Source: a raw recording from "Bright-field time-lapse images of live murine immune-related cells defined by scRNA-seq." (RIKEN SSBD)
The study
The depositors filmed single live mouse cells in bright field (Nikon Ti2-E, 20x objective), isolated them with an automated cell picker and typed each by single-cell RNA sequencing. One set covers three cell lines (T cell, leukemia, hematopoietic progenitor), the other primary peripheral blood mononuclear cells (CD4+ T, CD8+ T and B cells).

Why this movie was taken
It is one of many recordings pairing a cell's label-free images with its sequencing-defined type, and was not chosen for any event. It films one primary CD4+ T cell; any other cell in view is of unknown type. There is no fluorescent marker: grey levels are optical contrast and depend on focus. One focal plane, 30 frames, 1 min apart, 0 to 29 min. The 32 x 32 µm crop appears re-centred on the cell in each frame (inferred), so travel across the dish cannot be read. Frames were enlarged 4x from 0.32 µm pixels, so fine detail is limited (0.08 µm per pixel as shown); contrast is fixed, with no frames dropped or averaged. No treatment, stimulus or control is recorded; medium, temperature and substrate are unknown.

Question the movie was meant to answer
What do the shape, size, outline and internal texture of a live CD4+ T cell look like over 29 min, and do they change?

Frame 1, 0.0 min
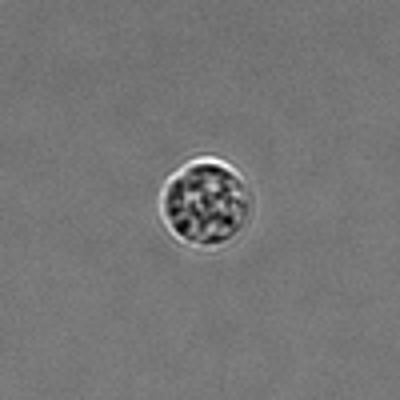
This is a single primary mouse CD4+ T cell, a circulating helper lymphocyte that recognises peptide on MHC class II through its T-cell receptor and, once activated, directs other immune cells with cytokines. In a resting T cell, the nucleus, packed with clumped chromatin, fills most of the volume and leaves a thin shell of cytoplasm with a few mitochondria. A contractile actomyosin cortex under the membrane holds the cell round. In other work, chemokines or adhesive surfaces make such cells polarise and crawl, and receptor engagement makes them spread and, over many hours, enlarge. Here no stimulus is recorded, so the movie asks how steady an individual cell's shape and texture are over half an hour.

At the start the cell is rounded and unpolarised, about 7 µm across, a size that fits a small, resting lymphocyte better than an activated blast. It shows no leading lamella or trailing uropod, and no neighbour touches it. The outline is not quite a circle: a shallow notch sets off a gently bulging arc, possibly a low bleb or a local difference in cortical tension. The coarse mottling inside probably combines chromatin clumps, organelles and surface folds, which unlabelled bright field cannot separate. The sharp, continuous border suggests an intact membrane, though viability is not directly tested.

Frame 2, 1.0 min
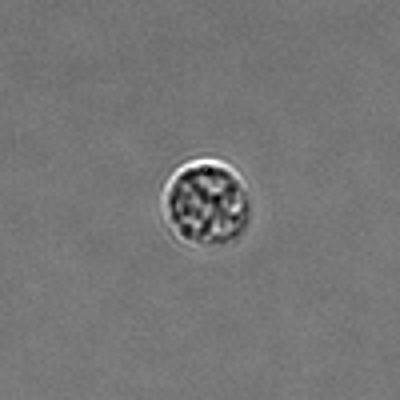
The T cell has rounded up: within a minute the shallow notch is gone and the bulging arc has merged into a nearly circular contour, with the diameter still close to 7 µm. A reversible dip like this fits a small cortical deformation. Blebs in other cells are typically retracted within about a minute as actin and myosin reassemble beneath the membrane, and cortical tension could equally have smoothed a passive dent. The cell may instead have rolled, carrying the notch out of profile, so an active retraction is only a guess.

The internal mottling is also largely rearranged, although a dense patch near one edge appears in a similar place in both frames. Wholesale chromatin remodelling in a minute is unlikely. Organelle movement, slight rotation or a focus shift, suggested by the weaker rim on one side, would explain it better. The cell still shows no polarity or spreading, so nothing suggests it has begun to crawl.

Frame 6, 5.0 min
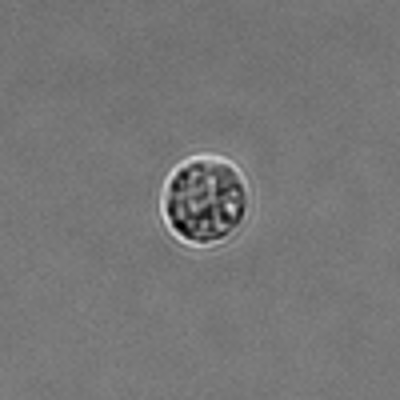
The T cell stays round, unpolarised and about 7 µm across, so over these five minutes it neither spreads nor starts to crawl, as expected of a resting lymphocyte with a tense actomyosin cortex and no recorded stimulus. Its edge is not quite static: at 3 min a shallow indentation sets off a paler, low bulge on one flank, which is mostly gone a minute later, and by 5 min the contour is smooth. A second brief dip like the one at the start suggests small, recurring cortical deformations, perhaps low blebs, though rolling or the focus shift implied by the changing rim could mimic them.

The mottling is rearranged in every frame, too much to follow any one clump. Because the nucleus fills most of such a cell, slow tumbling of a loosely attached cell is a likely contributor. Surface microvilli, which other work shows T cells remodel within a minute, and moving organelles could add to it.

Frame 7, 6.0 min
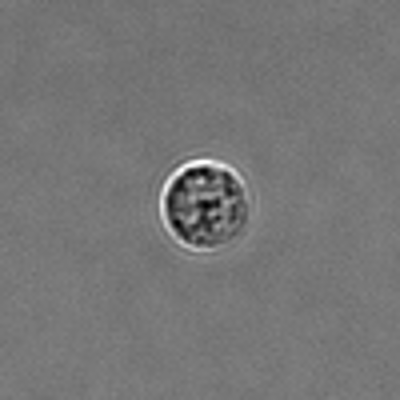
The T cell remains round, unpolarised and about 7 µm across, so its cortex is still holding the resting shape. One flank now looks different: its peripheral mottling has given way to a paler, finer-grained strip, and the bright rim fades where the contour bulges very slightly. This resembles the pale, low bulge at 3 min and could be another shallow bleb, with organelle-poor cytoplasm filling a spot where the membrane is less tightly held. Without a clear notch, a slight tilt or focus change explains it as well.

Most of the mottling is rearranged again, but a dense patch at the opposite edge keeps nearly the same place. If it is one structure, the cell did not simply tumble as a whole this minute. It may have turned about an axis near the patch, or organelles and surface folds shifted around it. Uneven optical shading at that edge could also make different material look like a fixed patch.

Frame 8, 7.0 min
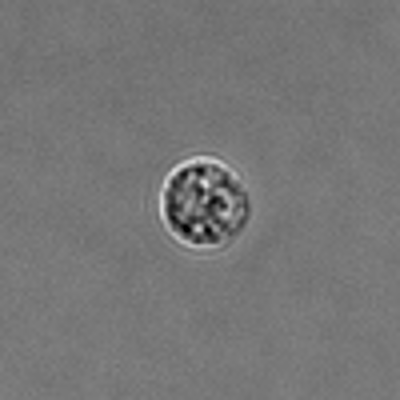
The T cell appears to be letting one flank bulge slightly while the rest of its cortex keeps it round and about 7 µm across. On the side that paled a minute ago, the contour now forms a low arc between a slight shoulder and a shallow corner, with a paler zone inside and a thin dark edge in place of the bright rim. These clearer borders strengthen the earlier guess of a shallow bleb, where cytoplasm pushes out membrane that is weakly held by cortical actin. If it is the same bulge, it has lasted about a minute, in the range of bleb lifetimes in other cells. The rim is fainter overall, so a focus change may add to the effect.

The central mottling is rearranged again, yet a dense patch persists near the opposite edge, which still argues against simple whole-cell tumbling. The bulge does not extend into a lamella and no uropod forms, so nothing indicates polarisation or crawling.

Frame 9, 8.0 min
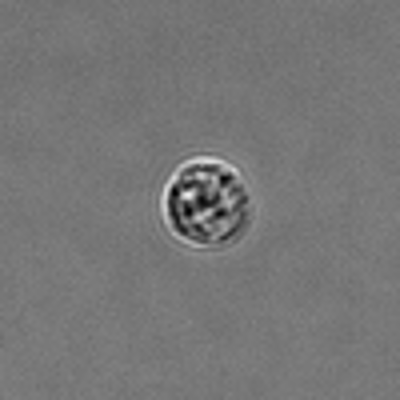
The T cell is smoothing out the low bulge of a minute ago, while a neighbouring stretch of its edge takes on the same look. The corner that bounded the bulge is gone, and the pale zone with a thin dark edge now lies farther round the same flank, below a slight indentation. One bleb may have subsided as another formed beside it, or a weakly held patch of cortex may have shifted sideways. The cell could also have turned and carried the bulge with it, and the faint rim there leaves focus as an alternative.

The dense patch near the opposite edge has lost its compact form, with a thin dark crescent now running along that side. This weakens my earlier case against whole-cell tumbling, since the patch was not a lasting landmark. With the rest of the mottling rearranged too, rotation is again plausible. The cell remains about 7 µm across and has no lamella or uropod, so it still looks like a resting cell.

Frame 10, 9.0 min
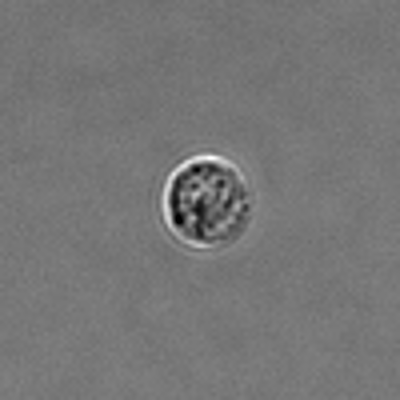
The T cell has smoothed its flank again: the slight indentation and the pale zone with its thin dark edge are gone, and fine-grained texture now reaches a nearly circular border. If the zone was a second shallow bleb, the cortex pulled it in within about a minute, as at 1 and 4 min. The rim is faintest on this flank, however, so a low bulge could be hidden there, and the cell may also have turned.

The interior has changed from coarse, high-contrast blotches to smaller, softer spots almost throughout. Chromatin would hardly be repackaged so quickly, so a different optical level through the cell, perhaps nearer its folded surface, is more likely. The dark crescent opposite persists beneath the brightest rim while the material around it changes, which favours the earlier suggestion that uneven shading, not a fixed organelle, marks that side. Still about 7 µm across and without a lamella or uropod, the cell remains in its resting shape.

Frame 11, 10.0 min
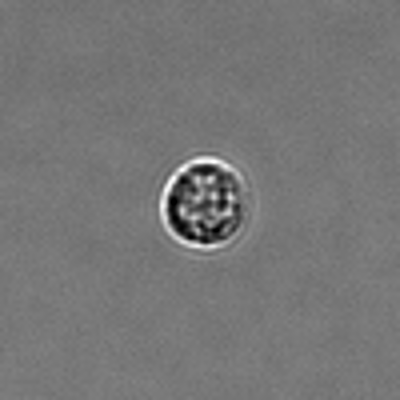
The T cell keeps its rounded, unpolarised shape, but the flank that has been changing is slightly flatter. Its textured contents now end farther in, leaving a narrow, almost featureless margin inside the faint outer halo. The cortex may have drawn that side in a little, or organelle-poor cytoplasm may fill a low bulge there, as suspected at 6 to 8 min. The rim is too weak on this side to place the membrane, so neither is certain.

Coarse, high-contrast blotches have replaced the finer spots of a minute ago. Such a quick reversal supports the view that the optical level or the cell's orientation changed, rather than its chromatin. The dark crescent now runs along most of the border, wherever the rim is bright, which further suggests edge optics rather than an organelle. With no lamella, uropod or clear size change from about 7 µm, nothing indicates activation or crawling.

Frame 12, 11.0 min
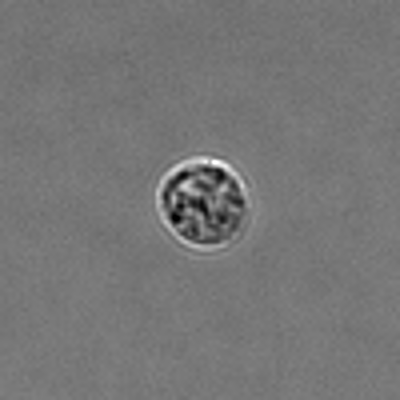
The T cell flattens one stretch of its border while the flank that looked drawn in a minute ago rounds out. On the flattened stretch, about a third of the way round from the brightest rim, the contour lies roughly 0.2 µm inside the circle that fits the rest of the cell, with slight shoulders at both ends. This is a little deeper than the notch at 0 min, and the rim there is still clear, so the shape change does not depend on guessing at a faded edge. A brief rise in local cortical tension could draw the membrane in; rolling a flatter face into profile is the main alternative.

On the earlier changeable flank, the textured contents again reach a nearly continuous border. Its rim has regained contrast, so tilt or focus could account for much of that filling. The dark crescent has broken into separate patches, and elongated, branching dark clumps replace the rounded blotches, more likely through turning or refocusing than chromatin remodelling. A tiny break in the bright rim might mark a membrane fold, but it is near the resolution limit. Still about 7 µm across, the cell shows no spreading or crawling shape.

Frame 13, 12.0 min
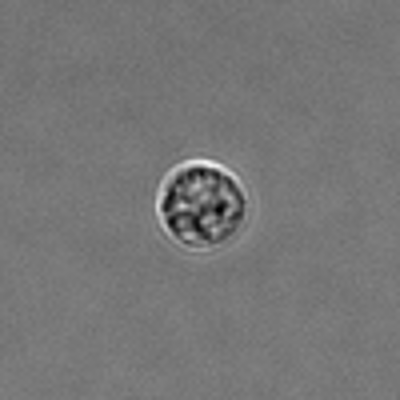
The T cell rounds out the stretch that was flattened a minute ago and again holds an unpolarised shape at about 7 µm. The contour there now lies within about 0.1 µm of a circle, so whatever pulled or turned it in lasted a minute or two at most, as a passing difference in cortical tension would. The previously changeable flank also stays smoothly curved. The tiny break in the bright rim is gone; if it was a membrane fold or microvillus, it was retracted or turned out of profile, but a one-frame mark this small may have no biological meaning.

Inside, a dark arc now encloses a paler, rounded area 2 to 3 µm across beside one edge. It could be the border of a nuclear indentation, a vacuole, or a surface bulge seen face-on, and a single focal plane cannot separate these. The compact dark spot near that edge is no longer distinct, and another lies deeper on the opposite side; nothing links the two. With the rest of the mottling also rearranged, rotation or a different optical level remains likelier than nuclear remodelling.

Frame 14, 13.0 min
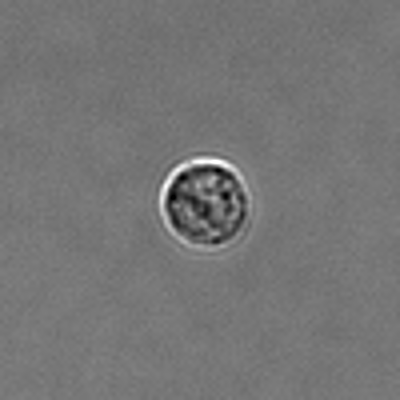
The T cell stays round, unpolarised and about 7 µm across, with an even border and no bulge or indentation, so its cortex is holding a quiet shape. The rim contour now strays from a circle by only about 0.06 µm on average, as even as in any minute so far with a clear rim.

Inside, the pale area enclosed by a dark arc is no longer recognisable. A dark band still runs inward from the same flank and a compact dark spot still lies on the opposite side of the centre, but the interior as a whole resembles the view at 12 min no more than unrelated moments resemble each other. These two marks are therefore not a safe guide to how far the contents moved. The arc and pale area may have turned out of view, or the optical level may now pass above or below them; a vacuole or nuclear indentation is neither confirmed nor excluded.

The dark border is again almost continuous as the rim brightens, so a focus change probably contributes. Nothing indicates spreading or crawling.

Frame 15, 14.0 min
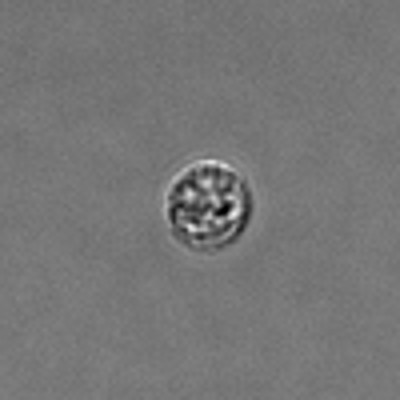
The T cell brings back the internal pattern it showed at 12 min, turned by roughly 20 degrees and shifted by about 0.4 µm, after a minute in which that pattern was not recognisable. The large elongated dark clump now lies where the compact dark spot belongs, and the similarity between the two views exceeds that of every widely separated pair of moments tested. The contents evidently lasted through the interruption, so the different view at 13 min was probably another optical level or a temporary turn, not a remodelled nucleus or cytoplasm.

The cell keeps a round, unpolarised shape at about 7 µm, but its bright rim has dimmed around most of the border, with a dark crescent on the opposite flank. The cell has probably shifted relative to the plane of focus. On one side a shallow corner marks the start of a paler margin with a thin, weak edge. Organelle-poor cytoplasm may again be filling a patch of loosely held cortex, though the focus change could produce the same look. A narrow pale arc inside the dark crescent could be thin cytoplasm beside the nucleus, a fold or an optical fringe. Nothing indicates spreading or crawling.

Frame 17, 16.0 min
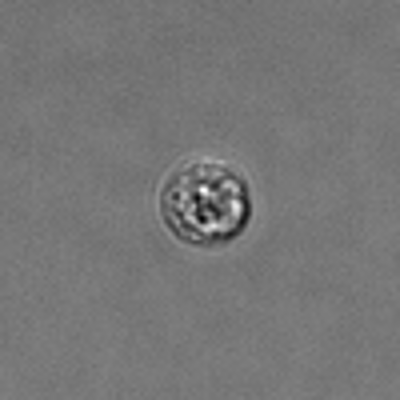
The T cell changes its view abruptly by 15 min and then holds nearly still, staying round and unpolarised. Over the next minute a central group of one bright and two dark spots keeps its arrangement, shifting by only about 0.2 µm and turning by some 10 degrees in the image plane. As with the view that returned at 14 min, this shows that internal structures persist, so the wholesale rearrangements between other minutes probably reflect turning or refocusing more than rapid remodelling.

The cell has also moved relative to the plane of focus. The rim that was brightest has almost disappeared, its strength down to about a quarter of its earlier level, and the opposite border is now a thick dark crescent. The pale, fine-grained flank with a weak edge lies on the faded side, so it is more likely to be an optical effect than a thick pocket of cytoplasm beside an off-centre nucleus, although that remains possible. By 16 min that flank has a smoother edge, and a small dark spot, perhaps an organelle or surface fold, has appeared inside it. The slightly different apparent width goes with the focus change and is not evidence of growth. No lamella or uropod has formed.

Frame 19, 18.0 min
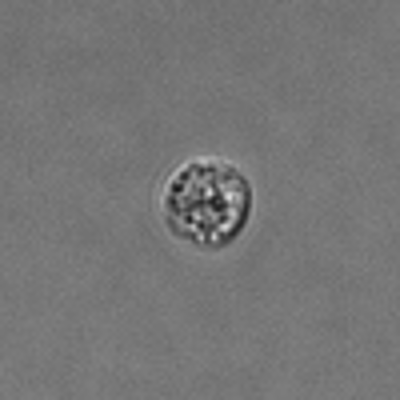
The T cell flattens one flank slightly and then may push out a low bulge there, a possible bleb. At 17 min this stretch of border is nearly straight; by 18 min it carries a pale, almost featureless cap, roughly 2 to 3 µm along the edge and under 1 µm deep, with a thin edge and a notch at one end. Cytoplasm probably pushed out membrane loosened from its actin cortex, while organelles stayed behind. The cell is still off its earlier focus, with a weak rim and a thick dark crescent on the far side, so the border is harder to place than at 0 or 11 min.

The central spot group is unrecognisable by 17 min, so that steady view lasted only about a minute. From 17 to 18 min the new internal pattern largely holds, shifted by about 0.5 µm without measurable in-plane turning. A large roll is therefore unlikely to have carried the bulge into profile, although a slight one could contribute. At 18 min dark spots line the formerly fine-grained flank, perhaps organelles or surface folds. The rest of the cell stays round and about 7 µm across, with no lamella or uropod, so a single bulge is not evidence of crawling.

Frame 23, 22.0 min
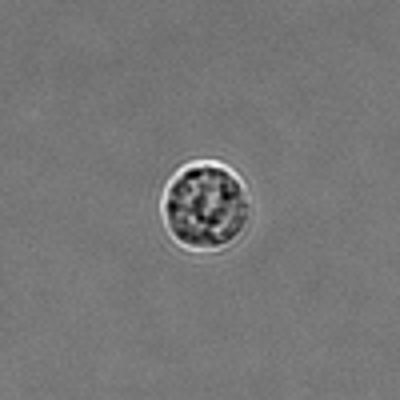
The T cell takes back the bulge seen at 18 min and ends the interval round, unpolarised and still about 7 µm across. The notch and pale cap are gone by 19 min, which fits a short-lived bleb whose cortex reassembled and pulled it in; in cytotoxic T cells made to bleb by Arp3 depletion, expansion took about 19 s and retraction about 32 s, while control cells showed no blebs (PMC7028084). Rolling or focus could also have hidden it. Minor unevenness follows: a shallow corner on a nearby flank at 19 min, then pale margins bordered by thin dark arcs at 20 min, which could be thin cytoplasm around the nucleus, low bulges or optical fringes. From 21 min the contour is nearly circular.

Inside, irregular streaks give way to a few compact spots at 20 min. Their arrangement is largely kept at 21 min, with almost no shift or turning, although their contrast falls to a speckled look. Fading contrast without rearrangement fits refocusing. At 22 min coarse dark clumps appear inside a rim about twice as bright, ending the weak-rim spell that began at 14 min, so the clumps are not evidence of chromatin condensation. Without a lamella, uropod or enlargement, the cell keeps its resting shape.

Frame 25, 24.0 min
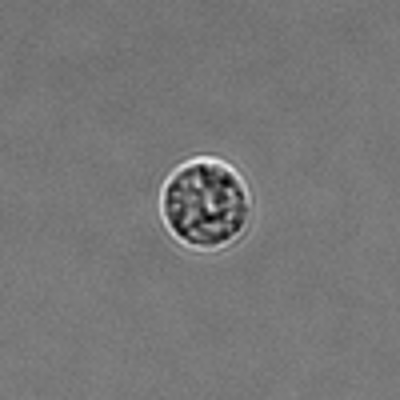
The T cell keeps its cortex taut and its shape nearly circular for these two minutes, with no notch or cap like the one at 18 min. At 23 min one flank loses its bright rim and shows a paler margin inside a weak edge, but by 24 min an almost complete rim encloses it. A low bulge could have come and gone, but without a corner or notch, a focus or tilt change is likelier.

The mottling breaks into smaller spots as the rim weakens, then becomes coarse again when it brightens. At 24 min the internal pattern matches that of 22 min better than almost all unrelated moments match each other, but only if it is turned by about 40 degrees in the image plane; without turning, the likeness is no better than chance. The 23 min view fits neither well. The cell may have spun partway on the spot, with its contents largely intact, while the focus changed and recovered; a chance match cannot be fully excluded. The slightly wider outline follows the stronger rim, so it is not evidence of growth. The cell remains unpolarised.

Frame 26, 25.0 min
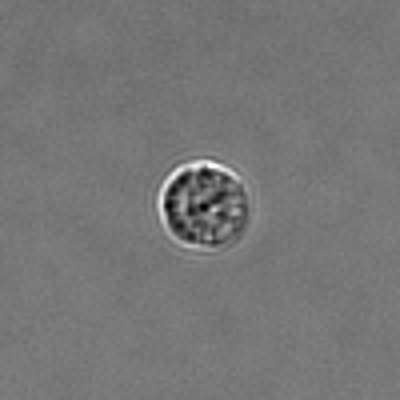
The T cell remains rounded and unpolarised, but its border is less even than a minute ago. The bright rim ends abruptly at a slight shoulder on one flank, and beyond it the edge is weak and the texture paler and finer. Nearby, the rim has a faint kink. A local loosening of the cortex could produce a very low bulge here, as suspected earlier. Without a notch or clear cap like that at 18 min, however, tilt or refocusing explains the weak edge equally well.

Dark patches now line the opposite flank, beneath the brighter rim, again suggesting that edge optics shape part of this pattern. Near the centre, a compact dark spot, an elongated clump and a small bright spot replace the previous arrangement. None can be matched confidently to the 24 min clumps, so that view did not last, and rotation or a new optical level remains likelier than chromatin change. The slightly narrower outline, still a little over 7 µm, accompanies the weaker rim and is not evidence of shrinkage.

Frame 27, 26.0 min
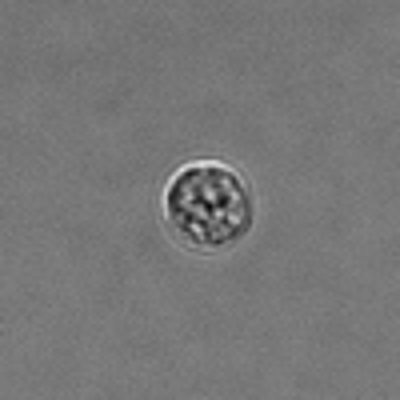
The T cell appears to push out a low bulge on the flank whose border looked weak a minute ago. A smooth, nearly featureless crescent, several micrometres long and under 1 µm deep, now lies outside the mottled contents and ends at a shallow corner. Cytoplasm has probably filled a stretch where membrane is loosely held by the cortex, leaving organelles behind, much as suspected at 18 min. This favours the low bulge I only suspected at 25 min.

The interior gives no firm support for the cell having stayed still. Near the centre a dark spot, a dark clump and a bright spot recall those at 25 min, but the whole pattern matches that minute little better than unrelated moments. It fits the 24 min view better, displaced by about 0.6 µm and turned by 20 to 30 degrees, as if the cell were rocking or spinning back towards that orientation. A turn could therefore have brought the bulge into profile. Focus or tilt contributes too: the bright rim has vanished from the lower flank beyond its abrupt end, so the apparent drawing-in there is uncertain. The main body stays about 7 µm across, without a lamella or uropod.

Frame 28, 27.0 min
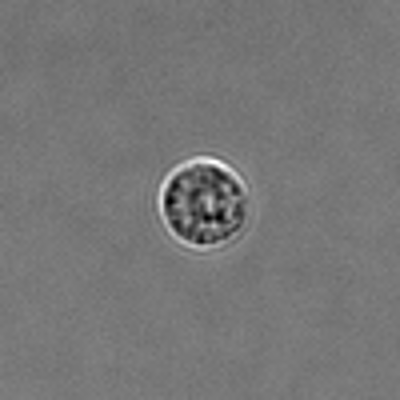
The T cell has largely taken back the low bulge of a minute ago. The smooth crescent and its corner are gone, and mottled contents again reach close to the border on that flank. A bleb retracted as cortical actin and myosin reassembled would behave this way, as after 18 min, and its lifetime would again be a minute or two. The flank is not fully smooth: the bright rim stops at a small break, where a pale gap interrupts the dark border, perhaps a fold left by retraction or the edge of a new shallow dent.

Two compact dark spots now sit side by side below the centre, under a bright bar. They match the central pair at 26 min, moved by about 0.9 µm and hardly turned in the image plane. The interior also closely matches the 24 min view, with almost no shift or turning. The cell thus seems to have rocked by some 15 degrees and returned to an earlier orientation, its contents intact, as a loosely tethered cell might. That small roll, together with the rim's return around the lower flank, could have helped carry the bulge out of profile. The cell stays about 7 µm across and unpolarised.

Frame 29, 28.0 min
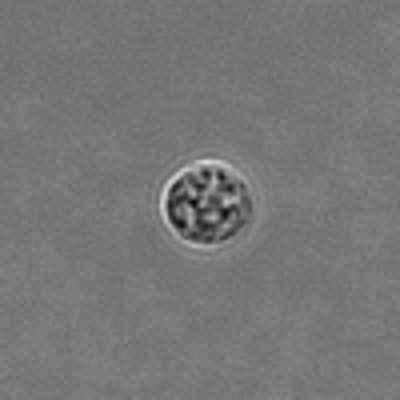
The T cell closes the small break in its border and may be pushing a very low bulge out from the same flank. Where the bright rim stopped a minute ago, the contour is now smooth. A pale, fine-grained crescent lies there, about 2 µm long and well under 1 µm deep, with a weak dark edge. Cytoplasm could be refilling a loosely held patch of cortex, which would fit the break having been a brief dent or fold. No notch or corner marks the crescent's ends, however, so this is weaker evidence for a bleb than at 18 or 26 min.

The paired dark spots below the centre are no longer recognisable, and branching dark clumps now surround a bright spot near there. A pale margin also separates the clumps from part of the neighbouring border. With the rim weaker almost all round, a turn or focus change probably explains most of this. The cell stays about 7 µm across, without a lamella or uropod.

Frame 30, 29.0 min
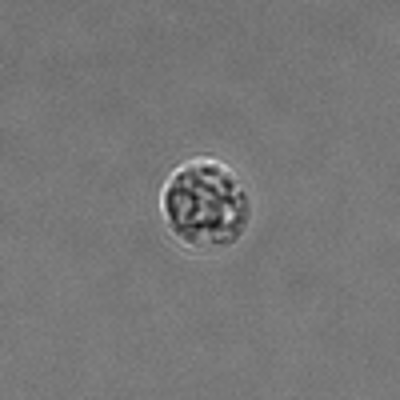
The T cell ends the recording round, unpolarised and a little over 7 µm across, but the side opposite its brightest rim looks loosely defined. A fine-grained zone there has only a weak edge, and a pale gap about 1 µm wide interrupts the dark border nearby. Organelle-poor cytoplasm may fill a low bulge or fold, but without a clear notch or cap, the fading rim favours tilt or refocusing. The faint crescent at 28 min therefore gains no firm support as a bleb.

Inside, a dark loop now encloses a paler area near the opposite flank, perhaps a nuclear indentation, vacuole or surface fold, and a dark band crosses below the centre. Neither can be traced confidently to the previous clumps.

Over 29 min, the cell's size and overall form have held, as expected of a resting lymphocyte, with a shallow notch at 0 min, a brief flattening at 11 min and possible blebs at 18 and 26 min. Its texture changed repeatedly, yet several internal patterns persisted or came back, so turning and focus probably explain most of the change. No spreading or crawling shape appeared.

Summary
A resting CD4+ T cell patrols for peptide on MHC class II. It is mostly nucleus, with a thin cytoplasmic shell and a contractile actomyosin cortex that keeps it round. In other work, chemokines or adhesion make such cells polarise and crawl, while receptor engagement makes them spread and later enlarge. With no stimulus recorded, this cell stayed rounded, unpolarised and about 7 µm across for 29 min, forming no lamella or uropod. Other T cells filmed in the same plate series do form tails and pointed protrusions, so a polarised shape would have been visible.

Its surface was less steady. A notch beside a gentle bulge at 0 min was gone by 1 min, and one stretch flattened by about 0.2 µm at 11 min and recovered by 12 min. Weaker dips or bulges appeared at 3 and 7 to 8 min. Pale caps under 1 µm deep at 18 and 26 min, gone or largely gone a minute later, are possible blebs, but the rim was weak at both times. The mottling changed in most minutes, yet some internal patterns held or returned, so turning and focus are the likeliest causes and chromatin remodelling is unlikely. From 14 to 21 min the rim faded and a dark crescent strengthened on the opposite side, probably because the cell and the focal plane moved relative to each other.

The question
The movie answers this partly. Shape and size are clear: the cell is round, with a rim circle of about 7 µm in every clear-rim minute measured, and small width differences follow rim strength, so they do not show growth or shrinkage. The outline is nearly circular at 13 and 24 min, within about 0.06 µm on average. It changes locally and briefly; 0 and 11 min show this best, because the rim there is clear, while 18 and 26 min are less secure and the weak edge at 29 min is ambiguous. The texture is coarse, mottled and variable, but one unlabelled focal plane cannot identify its structures or separate internal movement from turning and refocusing. Two other round CD4+ cells of the dataset kept more of their texture from minute to minute, though at a different apparent focus. One cell cannot represent all CD4+ T cells, and viability and activation were not tested.

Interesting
First, small surface changes disappear within a minute or two, suggesting that a quiet lymphocyte's cortex locally yields or contracts and then recovers. In T cells made to bleb by Arp3 depletion, blebs grew over about 19 s and retracted over about 32 s, whereas control cells did not bleb (PMC7028084). The timing fits blebs, but blebbing is not the expected behaviour of an undisturbed T cell. Confidence is moderate for the shape changes at 0 and 11 min, low to moderate for the bulges at 18 and 26 min, and low for mechanism. Imaging membrane and F-actin every few seconds, with and without myosin inhibition, would test it; a viability dye would check for early injury.

Second, the texture is replaced in most minutes, yet patterns persist from 15 to 16, 17 to 18, 20 to 21 and 26 to 27 min. The 12 min view returns at 14 min turned by about 20 degrees, the 22 min view at 24 min turned by about 40 degrees, and the 24 min view at 27 min unturned. A loosely tethered cell may rock and spin back and forth while its contents stay largely intact. Confidence is moderate. Fast z-stacks with nuclear and mitochondrial labels, comparing free and tethered cells, would separate rotation from organelle movement.

Third, many suspected low bulges lie on the side opposite the brightest rim. In the clear-rim minutes, the bright side keeps nearly the same direction while the internal pattern turns, so I favour optics for the faintest examples, with moderate confidence. The rim is more even and its bright side differently directed in two other round CD4+ cells, so this bias is not shared by the whole dataset. A persistently weak cortical region would fit poorly with a turning cell. Rotating the dish or illumination, with a membrane label, would distinguish them.

